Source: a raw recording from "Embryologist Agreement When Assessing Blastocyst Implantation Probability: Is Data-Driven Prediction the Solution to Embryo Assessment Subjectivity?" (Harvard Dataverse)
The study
Embryologists and a data-driven model graded videos of human IVF embryos for implantation probability, and three embryologists also gave morphology (Gardner) scores. Grades and outcome for this embryo are not given. There are no treatment or control groups.

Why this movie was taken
It is one recording of the collection made for that grading, not chosen for any event, and may be uneventful. It shows one living human embryo in a round microwell of a time-lapse incubator (EmbryoScope-type, inferred); the large ring is the well wall. Grey is label-free transmitted light at one focal plane; there is no marker. 464 frames, about 15 min apart with slightly uneven spacing, run from 0.7 to 116.6 h on the instrument's clock (zero inferred to be insemination); frame 100 = 25.6 h, 200 = 50.6 h, 300 = 75.6 h, 400 = 100.6 h. No stimulus is recorded; insemination method and culture conditions are unknown. Pixel size is unknown, so there is no scale. Around frames 14-78 the source is very dark (inferred illumination fault). Video is compressed, shrunk, unregistered, with corner labels blanked; abrupt whole-field shifts in position, focus or brightness are probably instrumental.

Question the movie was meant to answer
How does this embryo's appearance change over the recording, and when?

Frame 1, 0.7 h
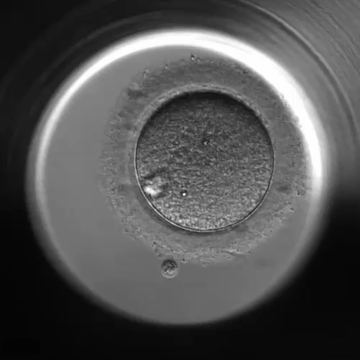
This is a human egg at the very start of development, a single large cell inside its zona pellucida, the glycoprotein coat that binds sperm and later holds the blastomeres together. Its cytoplasm carries the maternal mRNA, proteins and mitochondria that power the first divisions, until the embryo's own genome takes over, in human embryos mainly around the 4- to 8-cell stage. Normally sperm-triggered calcium oscillations release the egg from meiosis II arrest. It then extrudes a second polar body, forms two pronuclei, cleaves from about one day, compacts around days 3 to 4 and cavitates into a blastocyst by about day 5. The recording follows whether and when this embryo passes those steps.

At 0.7 h the egg is undivided: one smooth, round, granular cell nearly fills the zona, leaving little perivitelline space. No pronuclei are visible, as expected this early, so fertilization cannot be confirmed, and no polar body is clearly resolved. A rough refractile patch at the cortex may be an inclusion or a polar body lying over the egg. The zona is thick, with a ragged, speckled outer surface, and the small round cell outside is probably a leftover cumulus cell. Having so few cumulus cells this early would fit stripping for ICSI, but that is a guess.

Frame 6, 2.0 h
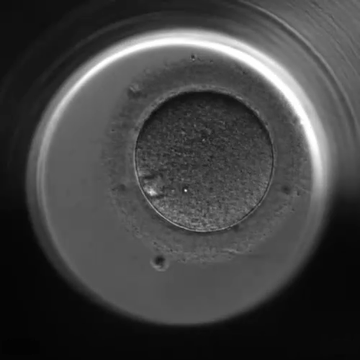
The egg is still a single undivided cell at 2.0 h, with no second polar body and no pronuclei visible. This does not argue against fertilization. After ICSI, human eggs usually need a few hours to finish meiosis II, and pronuclei generally appear later still. If a sperm has activated this egg, calcium oscillations and spindle work could be under way without showing in transmitted light. The cell keeps its smooth outline against the zona, so no polar body is bulging out in this focal plane.

The refractile cortical patch stays in place. A small bright inclusion near it shifts by a few percent of the egg's diameter, mostly before 1.2 h. A fainter one beside it shows only briefly, at 1.2-1.5 h, and has faded by 2.0 h. Both could reflect slow cytoplasmic movement or a small change in focal depth. The overall darkening is lighting, not cytoplasmic change.

The probable cumulus cell outside the zona changes more: its granular interior gives way to a dark core with a pale rim, mostly between 1.0 and 1.5 h, as it drifts slightly. It may be condensing as it dies, or simply rolling out of focus.

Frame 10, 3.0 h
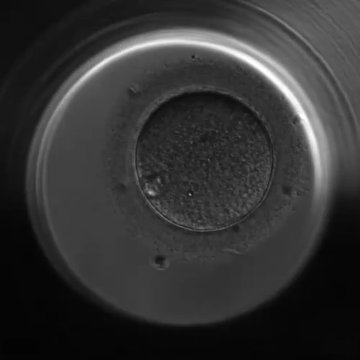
The egg is still one round, undivided cell at 3.0 h, with no pronuclei visible and its outline still smooth against the zona. The clearest change is in its interior: the bright inclusion moves inward from the cortex by about 2% of the egg's diameter by 2.5 h, then shifts back outward by 3.0 h, ending about as far from the centre as it began. The egg's outline stays put, so this is probably small cytoplasmic movement rather than a shift of the whole egg, but it has no net inward direction. Slow actin-driven flow accompanies activation in mammalian eggs, but one small jittering particle cannot show that this egg has been activated.

The cortical patch now looks more like a rounded cluster of bright granules than a smear. It could be an inclusion or vesicle cluster, or a polar body seen face-on; second polar body extrusion would be plausible at this hour, but no separate cell is resolved. The cytoplasm's coarser grain comes with dimming light and cannot be read as reorganisation. The probable cumulus cell has stayed unchanged since 2.0 h.

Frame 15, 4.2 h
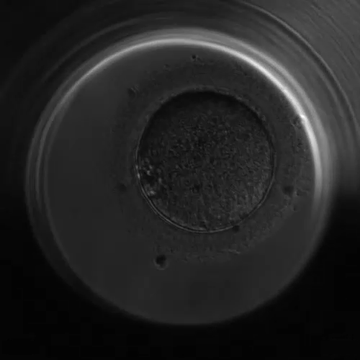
The egg's surface is remodelling beside the refractile patch, in a way that could be second polar body extrusion, the step that discards one set of maternal chromatids as meiosis II ends. The change is quick: little differs at 3.2 h, but by 3.5 h the egg's edge has separated slightly from the zona along that side. By 3.7 h the border there is notched, and the compact patch has spread into separate granules along the cortex and the narrow gap, where they remain at 4.2 h. The timing suits sperm-triggered exit from meiosis, in which an actomyosin ring pinches off the polar body. However, no rounded, separate body is resolved, so movement of a first polar body or its fragments, or local cortical contraction, remains possible.

The bright inclusion disappears from view between 3.2 and 3.5 h, probably carried out of the focal plane by cytoplasmic flow or a small rotation of the egg. Pronuclei are still not visible, so fertilization remains unproven.

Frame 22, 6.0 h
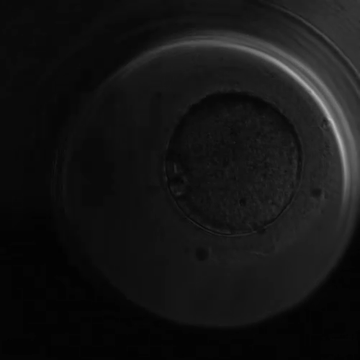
The cluster at the egg's edge now looks more like one or more polar bodies. From about 5.2 h its scattered bright granules give way to smooth, rounded outlines, and by 6.0 h a small body with a curved rim sits against the inner zona beside the egg. This strengthens the earlier reading that meiosis II may have finished around 3.5-4 h, with the discarded cell rounding up afterwards. Still, the light is failing, and a first polar body turned to a new angle could look the same.

Inside the egg, a small dark spot travels away from this cluster by roughly a tenth of the egg's diameter or more between 4.2 and 5.2 h, then stops. The zona marks do not move with it, so cytoplasmic streaming or slight rotation of the egg within its coat probably carries it. It is too small to look like a pronucleus, and none is visible, so fertilization remains unproven.

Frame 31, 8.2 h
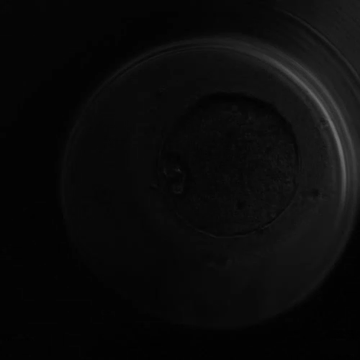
The egg shows no clear step forward between 6.0 and 8.2 h. It is still one undivided, round cell with no pronuclei visible. If it was fertilized, this is about when nuclear envelopes would be assembling around the maternal and paternal chromatin, as pronuclei usually become visible roughly 6-10 h after ICSI. In light this dim, they could be present but undetectable, so their absence says little.

The probable polar bodies or fragments stay beside the same part of the egg, as two or more curved, refractile outlines. Their persistence suits discarded cells held under the zona better than a passing cortical contraction, but does not show whether the second polar body is among them. The dark spot inside the egg barely moves, so the earlier cytoplasmic flow or rotation has not visibly continued.

Outside the zona, the probable cumulus cell shifts once between 6.0 and 6.2 h, then stays put, suggesting a loose cell displaced passively rather than crawling.

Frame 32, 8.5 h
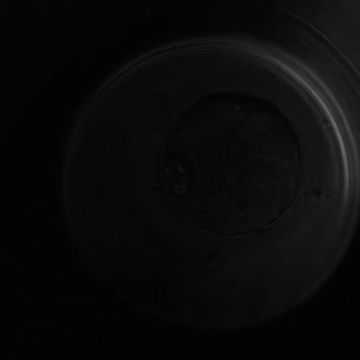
The egg makes no visible developmental step in these 15 minutes. It remains one round, undivided cell filling most of the zona, and a pause like this suits an egg that has finished meiosis or is assembling pronuclei, since both would be slow and internal. Even with the frame brightened, its granular cytoplasm shows no pronuclear outline or nucleoli. In light this poor at a single focal plane, that neither supports nor excludes fertilization.

The probable polar bodies keep their places at the egg's edge as two neighbouring refractile outlines, one irregular and one more oval. Two bodies would fit completed meiosis II, but a fragmented first polar body would look much the same. The dark spot within the egg looks fainter but has not moved relative to the egg, so focus or lighting is the likelier cause, and there is still no sign that the earlier cytoplasmic flow or rotation has resumed.

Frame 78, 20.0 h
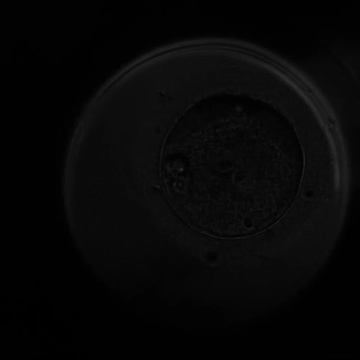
The egg has reorganised its cytoplasm without dividing. Its granular organelles draw inward and leave a smoother cortical rim, the halo typical of many human zygotes. The rim is faint around 12-14 h and by 20.0 h is broad on the side away from the polar bodies. In other work, microtubules growing from the sperm centrosome gather mitochondria around the pronuclei as they meet, so this favours activation and probably fertilization. From about 12 h a small cluster of bright and dark dots sits near the centre, and a less granular area with small dark spots, possibly nucleoli, becomes clearer beside it afterwards. No complete pronuclear envelope is traceable and pronuclei cannot be counted, so normal two-pronuclear fertilization remains unproven. Better focus after 8.5 h sharpens the grain, but the halo continues to develop afterwards.

The dark inclusion, now round and sharp-edged, edges toward the cortex, against the inward organelle movement, so it is probably a vacuole or lipid body. The probable polar bodies remain in place; one is smooth and rounded, while the other looks more granular from about 12.5 h onward, perhaps fragmenting.

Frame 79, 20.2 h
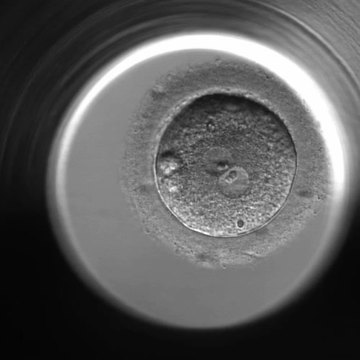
The egg is now clearly a zygote: two pronuclei lie side by side near its centre, as expected when one holds the maternal and the other the paternal chromosomes. With the lighting restored, one shows a crisp, round envelope, and its neighbour is paler, probably slightly out of focus. They almost certainly did not form in these 15 minutes, because the dark spots seen centrally in the dim frames match their nucleoli. This resolves the earlier doubt about fertilization in favour of a two-pronuclear zygote, although a third pronucleus out of focus cannot be excluded.

The nucleoli in each pronucleus gather on the side facing the other. In other human zygotes, microtubules and dynein draw chromatin and nucleoli to this interface, placing both genomes where the first spindle will capture them. The intact envelopes show that mitosis has not begun.

The round inclusion near the cortex and the granular polar-body cluster keep their places.

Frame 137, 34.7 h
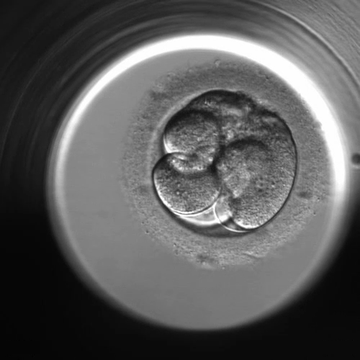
The zygote enters mitosis and cleaves abnormally. Both pronuclei are still visible at 20.5 h but gone at 20.7 h, leaving evenly granular cytoplasm, so the envelopes have probably broken down, letting a spindle capture both genomes. From about 22.0 h a bright fold reaches inward from the polar-body site, and cleavage shows abruptly at 23.0 h, a little over two hours after breakdown and close to the usual 2.6-3.1 h (PMC11989818). The surface then ruffles and blebs, and by 25.0 h three large cell bodies are distinct; the largest keeps the round inclusion. Reaching three cells within 5 h counts as direct cleavage, by one tripolar mitosis or two divisions in quick succession (PMC11180787), and risks chromosome missegregation. The step from two bodies to three looks more like quick succession, but overlap leaves this open, and a large anucleate fragment could look similar, as nuclei are not clearly resolved.

The three bodies shift and deform without clearly dividing until 33.0 h, while granular fragments, probably shed cytoplasm, persist beside them. Between 33.0 and 33.2 h the inclusion-bearing cell splits in two, ten hours after the first cleavage, a normal cycle length. More rearrangement leaves at least four unequal cells by 34.7 h; overlap prevents an exact count. Clear blebs form under the zona beside these daughters from about 33.7 h.

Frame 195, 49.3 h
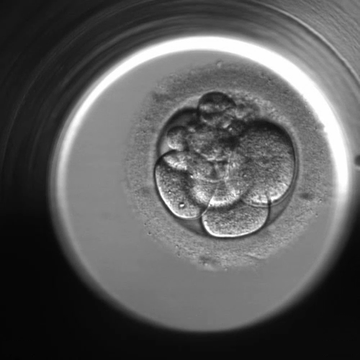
The embryo passes through an interphase of about eleven hours and then begins another cleavage round, with its cells out of step. After shifting against one another by 37.2 h, the large blastomeres mostly hold their arrangement through 44.5 h, probably replicating DNA between mitoses. From about 41.7 h a round outline with small dots, probably a nucleus, shows in the large cell opposite the inclusion-bearing one. It fades between 45.5 and 45.8 h, and by 47.5 h the cell has drawn away from the zona and rounded up. Envelope breakdown with mitotic rounding would fit, but no cleavage plane appears, so a shift of cell or focus remains possible.

The inclusion-bearing blastomere divides between 44.5 and 44.8 h, and only one daughter holds the inclusion. Across the embryo, beside the granular fragments, a small body bulges out from about 41 h, and that region then breaks into several unequal bodies by 49.3 h. Some may be daughter cells, but many are probably anucleate cytoplasmic fragments, so counting cells is unreliable; perhaps six or more are present. The clear blebs beneath the zona are resorbed by 35.7 h, as cytoplasm refills that space; a separate clear crescent on the fragmented side lasts until about 45 h. Distinct cell borders show no compaction yet, and the uneven, fragmented pattern remains compatible with an abnormal first division.

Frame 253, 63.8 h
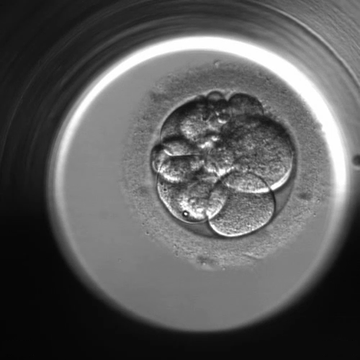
The embryo divides unevenly during these 14 hours: a central cell appears to cleave while its largest blastomere does not. At 53.5 h the central cell is one round body, and by 53.8 h two rounded bodies fill its place, a change fast enough to be cytokinesis, although overlap prevents certainty. The largest cell keeps one smooth outline throughout, and its lower neighbour also stays whole, already partly overlapping it and sliding further over it from about 57 h. A paler patch with small dots, probably a nucleus, shows in the large cell around 52-54 h and faintly near 59-60 h. This suits an interphase cell that either never lost its nucleus or rebuilt one after a mitosis without cleavage; a daughter hidden along the viewing axis is also possible. Failure of a blastomere to separate is known in human embryos as a form of reverse cleavage (PMC9355433).

The fragmented side changes too. Between 51.8 and 56.5 h a smooth, rounded cell fills the space there, through division or movement into focus, while a small body is pushed out against the zona. From about 62 h two neighbouring bodies meet along a straight border, perhaps pressed together or newly divided. Small fragments persist near the zona, and the inclusion leaves focus around 53-57 h but returns in the same blastomere. Cell borders remain distinct, so compaction has not begun; human embryos usually start it later.

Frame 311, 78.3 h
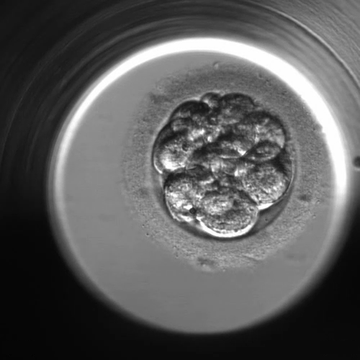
The embryo resumes cleaving, one large cell after another. The lower neighbour of the largest blastomere goes first: whole at 64.0 h, by 64.3 h it is two overlapping cells with a clear bleb beside them. The largest blastomere follows. It is still largely one mass at 67.8 h, but at 68.0 h two smaller cells with a cleft between them fill its place and remain separate through 78.3 h. Its cycle was therefore long, not permanently blocked, though its daughters may still carry chromosome errors from the first division. Elsewhere, smaller cells crowd the centre from about 68.5 h, and perhaps ten or more bodies are present, but overlap and fragments prevent a true count. The pair with the straight border gives way to one rounded cell by about 65.5 h, so they may simply have been pressed together.

From 75.8 h some inner borders become harder to trace, and the lowest cells press more broadly together by 78.3 h. E-cadherin adhesion and cortical tension drive compaction in other embryos, so this could be its start. The deeply scalloped outline shows it is not complete, and cell overlap could blur borders similarly. Fragments still line the zona.

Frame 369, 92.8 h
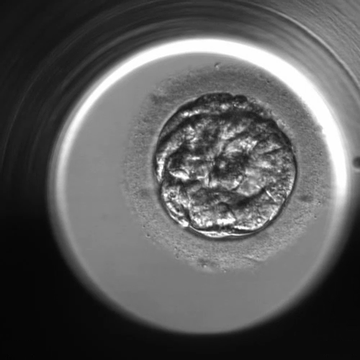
The embryo compacts into a morula, supporting the tentative start I noted at 78.3 h. Central cells begin losing their borders by 80.8 h, while peripheral cells still bulge at 83.1 h. The fastest smoothing comes between 83.1 and 88.1 h, leaving one dense, rounded mass. In other human embryos, actomyosin contractility raises tension at the outer surface while E-cadherin holds cells together, flattening them against one another and helping to set up inner and outer lineages.

Compaction appears partial: several rounded bodies remain outside the mass at 85.6 h, and a pale crescent and bleb at 88.1 h. These could be fragments or excluded cells; other studies find excluded cells are often aneuploid, but that cannot be judged here.

From 90.3 h internal borders and clefts reappear, and by 92.8 h the mass nearly fills the zona, its excluded material squeezed into a thin cap. Outer cells may be sealing and pumping in fluid to begin cavitation, but no clear blastocoel is visible, so cell reshaping or partial decompaction remains possible.

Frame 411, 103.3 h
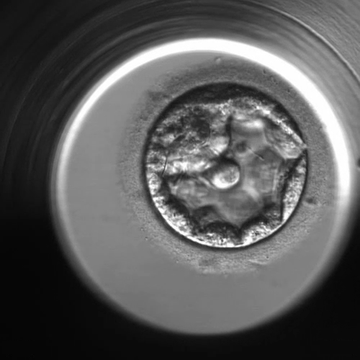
The embryo cavitates and becomes a blastocyst, which favours early cavity formation over lasting decompaction at 92.8 h. First the mass shrinks abruptly between 94.3 and 94.6 h, losing nearly a tenth of its diameter within one 15-minute step as it pulls away from the zona with a cell bulging out. It refills the space by about 96.3 h. So fast a loss and recovery probably means fluid escaping from an early, leaky cavity, although whole-mass contraction could do the same. Its outline is smooth by 98.1 h, as if outer cells have sealed together. A small pocket of clear fluid beside a smooth, round body is distinct by about 100 h, and the cavity expands fastest from 101 to 103.3 h.

In other mammalian embryos, Na⁺/K⁺-ATPase in the trophectoderm drives ions and water inward while tight junctions hold the fluid. Pressure probably stretches the outer cells here: they form a scalloped wall, the embryo's diameter grows by roughly 15%, and the zona thins.

A granular cluster on one side is probably the inner cell mass, though trophectoderm may overlie it. The round body now beside it could be an excluded cell or fragment. The earlier excluded cap has flattened to a dark crescent, so its fate is uncertain.

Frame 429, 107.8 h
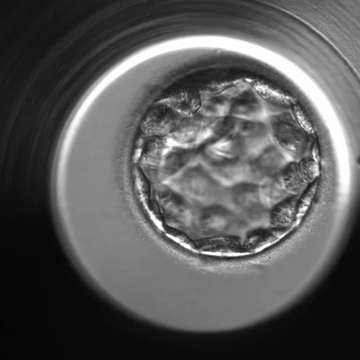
The blastocyst expands as its cavity enlarges. Its diameter grows by about 10%, slowly until 106.3 h and faster afterwards, which implies roughly a third as much volume again if it stays spherical. Continued ion and water transport into a sealed cavity probably drives this, and no collapse is seen. Under that load the trophectoderm flattens: its thick, scalloped cells thin out along the zona. From about 106.3 h a network of polygonal borders shows cells face-on across the cavity. The surrounding zona also narrows, but is not visibly breached.

The granular cluster, the probable inner cell mass, becomes less bulky and spreads along its side of the wall, so its true size and compactness remain uncertain. Opposite it, a rounded cell appears at the wall by 104.1 h, with two rounded outlines there by 106.3 h. This could be a trophectoderm division, though no chromosomes are resolved.

The smooth round body loses its outline after 106.3 h, making a stretched wall cell as plausible as my earlier excluded cell or fragment, unless it simply left focus.

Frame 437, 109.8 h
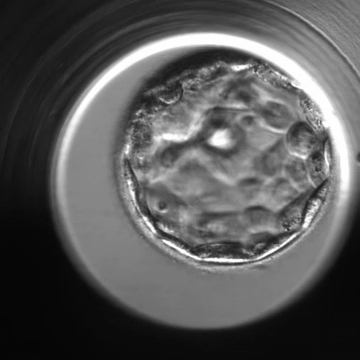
The blastocyst keeps expanding, with fluid entering its cavity faster than any leakage releases it. Its diameter grows by roughly another 10% without a visible collapse, or about a third more volume if it stays spherical; this takes two hours, so it is swelling about twice as fast as before. The trophectoderm wall stretches and smooths: a pointed corner near the inner cell mass side flattens by 109.6 h, and many wall cells thin into narrow arcs. The zona narrows too, without a visible breach, so hatching is not shown.

The granular probable inner cell mass spreads into a thinner layer, though one rounded cell stays distinct there. A dark strand extending from this region toward the wall at 108.1 h is no longer continuous by 108.6 h. It may be a stretched cell border or cytoplasmic bridge that moved or gave way.

Opposite this cluster, one rounded wall cell stands out at 108.8 h, and two adjacent ones by 109.6 h, one bulging inward at 109.8 h. Mitotic rounding or division is plausible, since trophectoderm proliferates during expansion, but cell detachment is also possible and no chromosomes are resolved.

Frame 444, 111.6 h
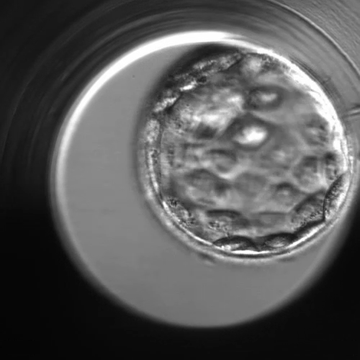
The blastocyst first keeps expanding, then gives back some volume. Its diameter rises by several percent up to 111.3 h, then falls by about 5% by 111.6 h, or roughly 15% in volume if it stays spherical. At that point the zona looks thicker, a band separates it from the inner border on the side near the inner cell mass, and some wall cells bulge inward again, as if tension had eased. A brief leak through tight junctions or trophectoderm contraction could cause this; blastocysts often shrink and re-expand in other studies. The embryo also shifts within its stationary well and shows different cell borders, so rolling or refocusing could account for part of the change. No zona breach is visible.

Before that, the rounded wall cell opposite the inner cell mass loses its sharp dome between 110.3 and 110.8 h, and the one beside the mass flattens to a shallow cup. This suits cells re-spreading after mitosis better than detachment, though neither division was seen. A bright-edged lobe persists near the granular region, perhaps inner cell mass out of focus.

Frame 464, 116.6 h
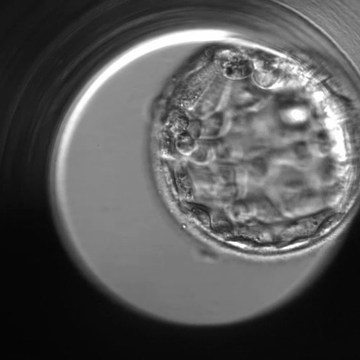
The blastocyst does not clearly re-expand; instead its wall cells gather and round up, and it probably begins to hatch. Its diameter falls a little further by 112.1 h and then stays roughly level, and lower trophectoderm cells remain thick and bulge inward. This supports the eased tension I suggested at 111.6 h, although the embryo also appears to roll.

From about 113.8 h, sharply bordered cells appear at the wall near the probable inner cell mass. By 114.8 h the wall there is notched, and by 115.8 h a tight group of rounded cells has formed. From 115.3 h a small rounded body, roughly a tenth of the embryo's diameter and out of focus, bulges beyond the outer edge of the zona at this same place. It is absent at 115.1 h and stays at that edge, changing shape and position, through 116.6 h. By then elongated cells or borders fan out inside from the group, as if pulled toward it. Herniation of trophectoderm through a zona breach is what defines a hatching blastocyst (PMC9355433), and losing tension and fluid there would limit expansion. The opening itself is not in focus, so a shed bleb or loose fragment stuck to the zona remains possible.

The recording ends with an expanded blastocyst that reached this stage despite its probably abnormal first cleavage; its ploidy and implantation potential remain unknown.

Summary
The zygote begins development on maternal stores, divides without growing inside its zona, then builds a sealed epithelium that inflates it. Surface remodelling at 3.2-4.2 h may be second polar body extrusion. Organelles draw inward by 20.0 h, and two pronuclei are clear at 20.2 h, though they probably formed earlier. The envelopes are gone by 20.7 h. The cell cleaves at 23.0 h, shows three large bodies by 25.0 h, divides again at 33.0-33.2 h, and has at least four cells by 34.7 h. Later cleavages are asynchronous and fragmented; the largest blastomere visibly divides only at 68.0 h. Borders blur from about 75.8 h, and compaction is fastest at 83.1-88.1 h, probably through adhesion and cortical tension. An abrupt shrinkage at 94.6 h may be an early cavity leaking. A cavity is distinct by about 100 h, probably filled by trophectoderm ion transport, which draws in water. The blastocyst expands until about 111.3 h, stretching its wall and thinning the zona, then loses some volume. From 115.3 h a small body bulges outside the zona beside gathered wall cells, probably the start of hatching.

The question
The movie answers this clearly for the main sequence and only partly for details. The embryo changes from an undivided egg (0.7 h) to a zygote with pronuclei (20.2 h), an uneven cleavage-stage embryo (23.0-78.3 h), a partly compacted morula (about 88 h), and a blastocyst with a cavity (about 100-103.3 h) that is expanded and probably starting to hatch at the end (116.6 h). Darkness hides when the pronuclei appeared (8.2 h shows how little is visible). A single focal plane, overlap and fragments prevent reliable cell counts; the late shrinkage is partly confounded because the embryo also shifts, and the opening in the zona is never in focus. Appearance alone does not give ploidy or implantation potential.

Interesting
First, the zygote went from one cell to three within about two hours (23.0-25.0 h), yet formed a blastocyst. In one large series, only 4 of 922 zygotes that split straight into three became blastocysts, while those that reached three through quick successive divisions did better (PMC11180787), so this embryo may belong to the second kind. Missegregated cells could later have been excluded. I am moderately sure of the direct cleavage and unsure of its type and consequences. Multi-plane imaging could settle the division, and sequencing single cells and excluded material in donated embryos could test exclusion.

Second, the largest blastomere showed no cleavage until 68.0 h, although its nucleus faded and it rounded up at 45.5-47.5 h, and a nucleus-like patch returned by about 52-54 h. It may have entered mitosis without separating, or DNA damage or abnormal chromosome content may have delayed its cycle. The lack of visible cleavage is fairly secure, but a hidden daughter is possible and the cause is a guess. Live DNA and cell-cycle reporters in research embryos could test it.

Third, the blastocyst lost volume around 111.6 h, then wall cells gathered (114-116.6 h) where a body emerged beyond the zona (115.3 h). Leaky junctions, contraction or a zona breach could link these; I am fairly confident of the outside body, less so of the order of cause because rolling contributes. Three-dimensional imaging of volume, zona and actin, with dextran to detect leakage, would separate these.

